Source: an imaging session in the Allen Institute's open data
# Inhibitory neurons in visual cortex report the changes a mouse lets pass

A mouse trained to lick whenever a picture changes was given eight new pictures. It did well on six and largely ignored two. When the least successful picture appeared, it licked 23% of the time, although it licked 90% of the time when that same picture was replaced.

The inhibitory neurons of its primary visual cortex had no such blind spot. They answered that picture as strongly as the best-detected one, though the other neglected picture drove them least, and they kept marking changes after the mouse gave up. Their brief response to a change depended little on what the animal did next. Their slower activity followed both the animal and the screen: most of them dimmed for seconds when the mouse stopped running, and nearly a third brightened when the screen stayed blank. These slow signals were strongest at different depths.

## The cells and the task

Cortical inhibition comes from several families of interneuron. From other work, parvalbumin (PV) cells restrain the cell bodies of excitatory neurons, somatostatin (SST) cells inhibit their dendrites, and VIP cells mainly inhibit other interneurons. Layer 1 has further types of its own. In this male mouse, nearly eight months old, the calcium indicator jGCaMP8s was targeted to all inhibitory neurons. The families were recorded together and cannot be told apart, so every family name attached to a result below is a guess.

The Allen Institute recording followed 802 cell bodies, 9.5 times a second, in eight planes from 35 to 372 µm deep, roughly layer 1 to layer 4. For an hour a picture flashed for 250 ms every 750 ms. It repeated and then changed, 285 times in all, and a prompt lick after a change earned water. On 163 occasions a flash was left out. Five minutes of grey screen came before and after the task, and a film came last. This is the stage of the protocol at which unfamiliar pictures replace the training set, although the record does not confirm that it was the mouse's first day with them.

The mouse ran most of the time, typically at about 36 cm/s. Until its last reward, at 53 minutes, it caught 70% of changes and licked at 5.8% of ordinary repeats.

Activity is given as percentage change in fluorescence (ΔF/F), with the glow of the surrounding axons and dendrites subtracted in full. That choice matters, because the glow itself follows every flash. With a lighter correction 93% of cells seem driven by the flashes; with the full one, 65% are.

## A change doubles the response, whether or not the mouse acts

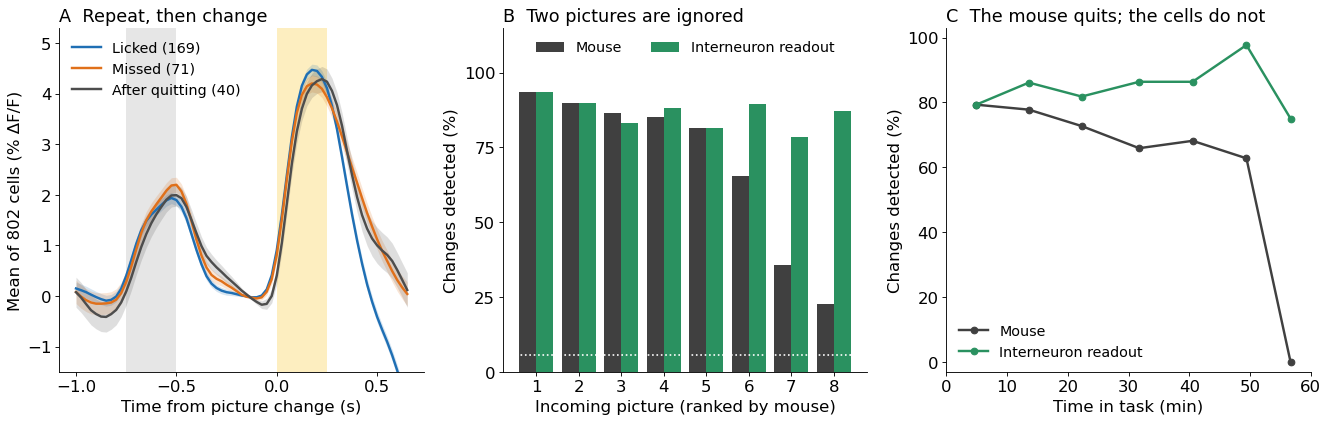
*A: mean activity around a repeated flash (grey) and a change (yellow). B and C: detection by the mouse and by a weighted sum of the cells. The dotted line in B is the false-alarm rate of both.*

A repeated picture raised the average cell's fluorescence by 1.7%, and a changed picture by 3.7%. The increase was reliable in 246 cells, and only five did the opposite. It appeared at every depth, and was just as large on the 37 changes at which the mouse barely slowed.

Changes that drew a timely lick evoked 3.8%, and missed changes 3.7%. After its last reward the mouse let 40 changes in a row go uncollected, and those also evoked 3.7%. A weighted sum of the cells, tested on trials it had not been fitted to and held to the mouse's own false-alarm rate, detected 87% of changes while the mouse was working. It detected 82% of those the mouse missed, and 75% after the mouse had quit.

Not every missed change went unnoticed. Thirteen of the 71 misses were licks that came just too late, and the mouse slowed by about 8 cm/s on average at changes it did not lick for, even after quitting. Yet the 24 misses with neither a lick nor a slowing still evoked 3.6%, and the weighted sum caught 79% of them.

The two ignored pictures, singled out after the fact, make the sharpest case. Changes from the other six into these two drew a timely lick on 11 of 51 trials. Changes in the reverse direction drew one on 45 of 51. The interneurons' response was 3.7% in both directions. The most ignored picture evoked 4.2%, against 4.3% for the best detected, and the weighted sum caught 87% of its arrivals. It still caught 81% when that picture was withheld from the fitting.

The cells were not wholly unrelated to the choice. The second ignored picture did evoke the weakest response of the eight, 3.0%. With picture and running speed held equal, the weighted sum was also higher on hits than on misses, by about a quarter of the gap between a repeat and a change. Weak sensory evidence may therefore explain some misses. There was no sign of it for the most ignored picture, although this patch of cortex, 0.4 mm across, sees only part of each picture.

Lopsided detection of picture pairs is known in this task, and a model built on adapting synapses captures part of it (Hu and colleagues, 2021, PLoS Computational Biology). Here the lopsidedness was absent from the interneurons' average response. My guess is that interneurons pool their excitatory neighbours broadly, whereas the circuits that trigger licking listen to a narrower set shaped by the training pictures. Some new pictures would then excite the cortex well and the decision poorly.

## Adaptation is quick, and a pause partly undoes it

The extra response to a change lasted one flash. In 79 sequences that began without licking, the response went from 3.7% on the first flash to 1.6% on the second and 2.0% on the third. It was still 1.5 to 1.8% on the ninth to fourteenth. Longer history added nothing measurable. A change after 10 or 11 flashes evoked the same response as one after 18 or more, and it did not matter whether the previous change had been rewarded.

Leaving out a flash lengthened the grey gap from 0.5 to 1.25 seconds. When the same picture returned, the population responded with 2.5%, and its pattern lay about halfway between a repeat and a true change. The mouse was often fooled. It licked at 34% of these returning pictures (28 of 83), nearly six times its usual false-alarm rate, yet during only 3% of the omissions themselves.

The probable mechanism is depression in the pathways carrying the current picture. A different picture uses rested synapses, and a pause lets the tired ones partly recover, so both look like news. Hu and colleagues proposed this account and saw the same licking pattern. Two observations here call for caution. In some cells the larger step reflected a lower starting level and no higher peak. And the returning pictures that provoked a lick looked no more like changes than those that did not. The cells matched the mouse's error on average without predicting it trial by trial.

## The upper interneurons climb when the screen is blank

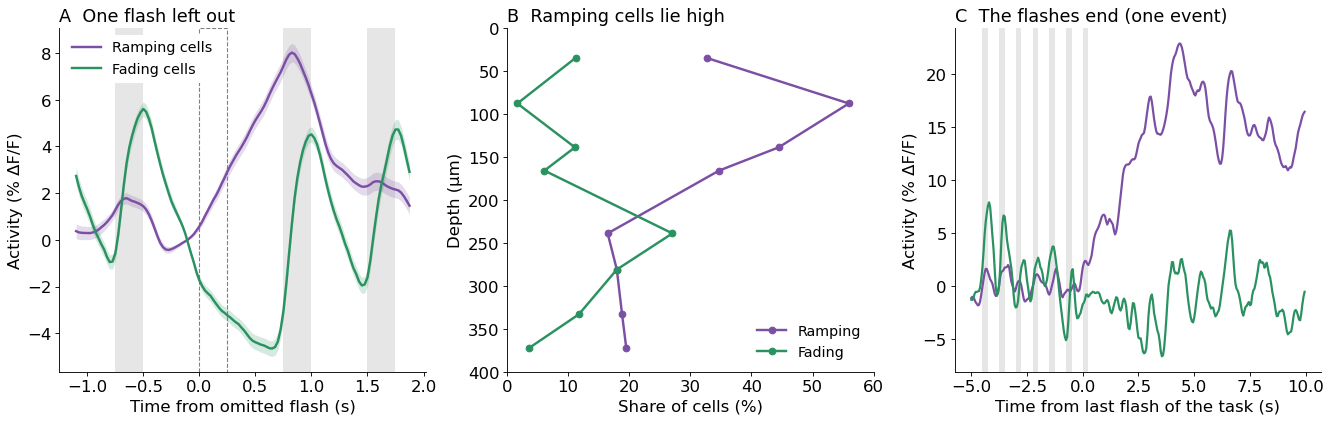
*A: cells classified on half the omissions and shown on the other half; the dashed box is the missing flash. B: their depths. C: the same groups when the task ended.*

During an omission, 249 cells (31%) ramped upward and 90 (11%) faded, each group by about 5% ΔF/F. These were consistent traits: the cells' responses on alternate omissions correlated at 0.84, and ordinary flashes produced no such groups. When the task ended, the ramp carried on for about four seconds and reached 23%, although that is a single event.

Ramping cells made up 56% of the population at 88 µm and only 16 to 20% from 239 µm down. Fading cells were nearly absent at 88 µm (2%) and commonest at 239 µm (27%). The surrounding glow also ramps, so a lighter correction finds fewer fading cells and a milder contrast in ramping, 61% at 88 µm against 35 to 43% in the deep planes.

The ramp could be an alarm that an expected picture has failed to come, but two things favour a plainer reading. It began slightly before the flash was due and passed smoothly through that moment. More tellingly, the same cells preferred a blank screen minutes later, when no flash was due. At matched running speed, 82% of ramping cells were more active on prolonged grey than during the task, against 13% of fading cells. Comparing grey with the film gave nearly the same split, 86% against 14%.

These look like cells that sustained visual input holds down, and that recover when it stops. Their depth and behaviour suggest that many are VIP cells, and the fading cells could include the SST cells that inhibit them. Huang and colleagues (2026, Science Advances) likewise concluded, from passively viewing mice, that such ramps are relaxation after a stimulus and do not require prediction.

If this was the first day with these pictures, it is surprising that the ramp was so widespread. Garrett and colleagues (2020, eLife) found that VIP cells ramp during omissions of familiar pictures, but are driven by novel pictures and show little omission activity among them. The ramping cells here had some of both characters. They responded three times as strongly to a change as to a repeat, and they already ramped by 3.9% in the first ten minutes.

The ramp grew from 4.0% in the first third of the hour to 5.8% in the last, which might be familiarity setting in. However, the ramp was also twice as large during running as near standstill (6.1% against 2.8%), and the mouse ran faster later on. With behaviour taken into account, the growth was only borderline.

## Stopping dims most interneurons, most of all near 280 µm

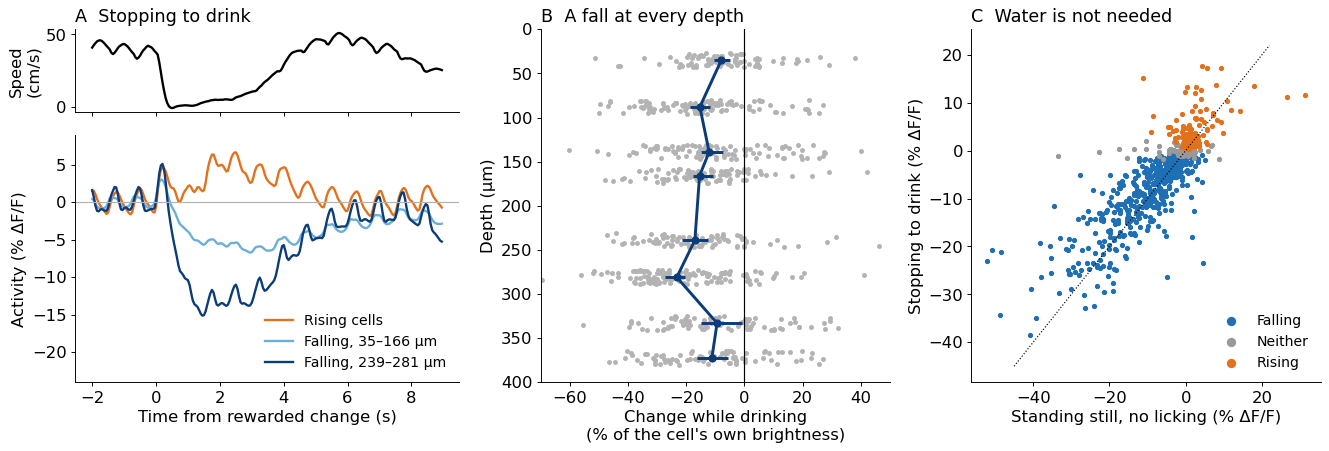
*A: running and activity around rewarded changes. B: each cell's change during drinking, relative to its own brightness above the surrounding glow, with the median and its 95% interval at each depth. C: the change during drinking against the effect of standing still without licking.*

Each success ended in a halt of about three seconds while the mouse drank. Between 1.5 and 3 seconds after the change, 550 cells (69%) had fallen below their earlier level and 115 (14%) had risen above it. The average fall was largest at 281 µm, where it reached 12% ΔF/F, more than twice the response to the change itself, and 84% of cells took part.

The shallowest and deepest cells seemed to fall far less, by about 1 to 3%, but they were dim, and background dilutes the ΔF/F of a dim cell. Measured against its own brightness, the typical cell fell at every depth: by 8% at 35 µm, 12 to 17% from 88 to 239 µm, 23% at 281 µm and about 10% in the two deepest planes.

It would be easy to call this a reward signal. Late in the task, however, the mouse stood still for a total of 31 seconds without licking or drinking, and nearly the same cells fell and rose (rank correlation across cells, 0.81). The falling cells lost 7.8% then, against 8.8% while drinking. Stillness in front of the grey screen gave a similar, weaker match (0.58). Most of the effect thus belongs to stopping, or to the change in arousal that goes with it.

The depths also differed in pace. Among cells that tracked running well, those at 239 µm and below followed it with a typical time constant of 0.8 seconds, and those above with 2.5 seconds. Such delays argue against simple movement of the brain under the microscope, which should act at once.

Running is known to raise the activity of most VIP and SST cells, and to affect PV cells differently at different depths (Dipoppa and colleagues, 2018, Neuron). State dependence also varies among fine molecular subtypes (Bugeon and colleagues, 2022, Nature). The peak near 280 µm may reflect a local concentration of running-sensitive types, driven by neuromodulators or by the excitatory cells around them. The rising minority may be cells that those types normally suppress. Whatever the cause, this mouse drank its rewards while most of the local interneurons were less active. Since some interneurons inhibit others, that need not mean less inhibition of excitatory cells, and whether it helps the cortex learn is an open question.

## Each picture leaves a pattern that outlasts it

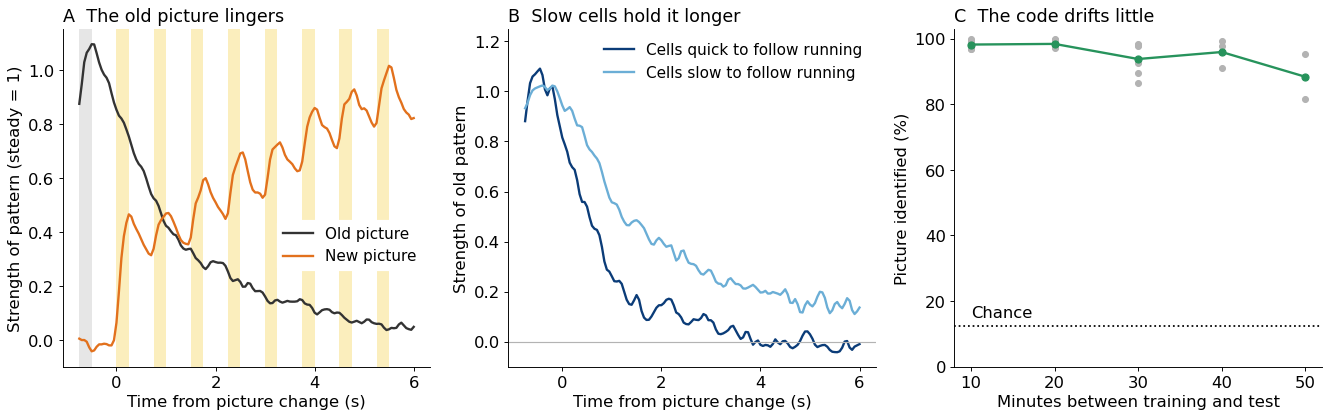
*A: the population patterns of the old and new pictures after a change. B: decay of the old pattern in two groups of cells. C: picture identification across the hour, after allowing for behaviour and slow shifts in baseline.*

Interneurons are often described as broadly tuned, and only about a third of these cells stepped up by measurably different amounts for different pictures. Their sustained levels were far more telling. After allowing for running, licking and time, 90% of cells held levels that depended on the picture, typically differing by about 8% ΔF/F between best and worst. Together they identified the picture on 99% of repeated flashes, where chance is 12.5% and running and licking alone gave 14%. They did equally well in the grey gaps between flashes.

This pattern was slow to turn over. On the first flash of a new picture, it still indicated the old picture 80% of the time. The new picture won on 69% of second flashes and 93% of third flashes. The old pattern decayed with a time constant of about two seconds.

That resembles the short-term memory the task requires, but the evidence favours something duller. Cells that followed running quickly lost the old picture quickly (1.0 second), and cells that followed running slowly lost it slowly (2.4 seconds), a difference that remained when the mouse kept running. The new picture's arrival made no abrupt dent in the decay, although slightly less of the pattern survived a change than an omission (65% against 72%). Meanwhile the quick step at the first new flash already identified the new picture 73% of the time. New input therefore arrives promptly, on top of a residue that fades at each cell's own pace. Slow clearance of calcium is the most economical explanation, and it could also account for the difference in pace between depths. Only electrical recording could show whether firing persists as well.

## An hour with new pictures changes little

Responses to novel pictures might be expected to shrink over some 500 to 700 showings of each. They did not. Changes evoked 3.7%, 3.6% and 3.9% in successive thirds of the hour. Repeats, at matched running speed, evoked 1.6%, 1.6% and 1.7%. Even the first appearances of the pictures in the session evoked only 4.3 ± 0.5%, not clearly more than later ones.

Preferences drifted slightly. A typical selective cell's profile across the eight pictures correlated at 0.80 between the two half-hours, against 0.85 between halves drawn at random. Its favourite picture stayed the same in 55% of cases, against 60% for random halves, so most apparent switching was measurement noise. A readout fitted to one ten-minute stretch identified 98% of pictures in the next stretch and 88% fifty minutes away, or 75 to 80% with no allowance for behaviour and slow shifts in baseline. The focal planes ended within 1.5 µm of where they began, so the small drift may be biological, though the mouse's changing state could produce it.

The mouse did not learn its two neglected pictures either. It caught 8 of their first 20 arrivals and 4 of their last 20. The weaker responses to familiar pictures reported by Garrett and colleagues followed long training. If the pictures were new that day, this session suggests that, for interneurons as a whole, that weakening needs more than an hour's exposure, and perhaps needs the time between sessions.

## What one mouse can show

These results come from one patch of cortex on one day, and none involves manipulating the circuit. Excitatory cells and the pupil were not measured, so the source of the interneurons' drive is inferred, and arousal cannot be separated from running. A signal that can be read from these cells is not necessarily one the brain uses. Within those limits, the interneurons carried a dependable report of visual change, set on a background that shifted with locomotion and with the presence of anything to see. Most of this mouse's misses happened with that report intact.

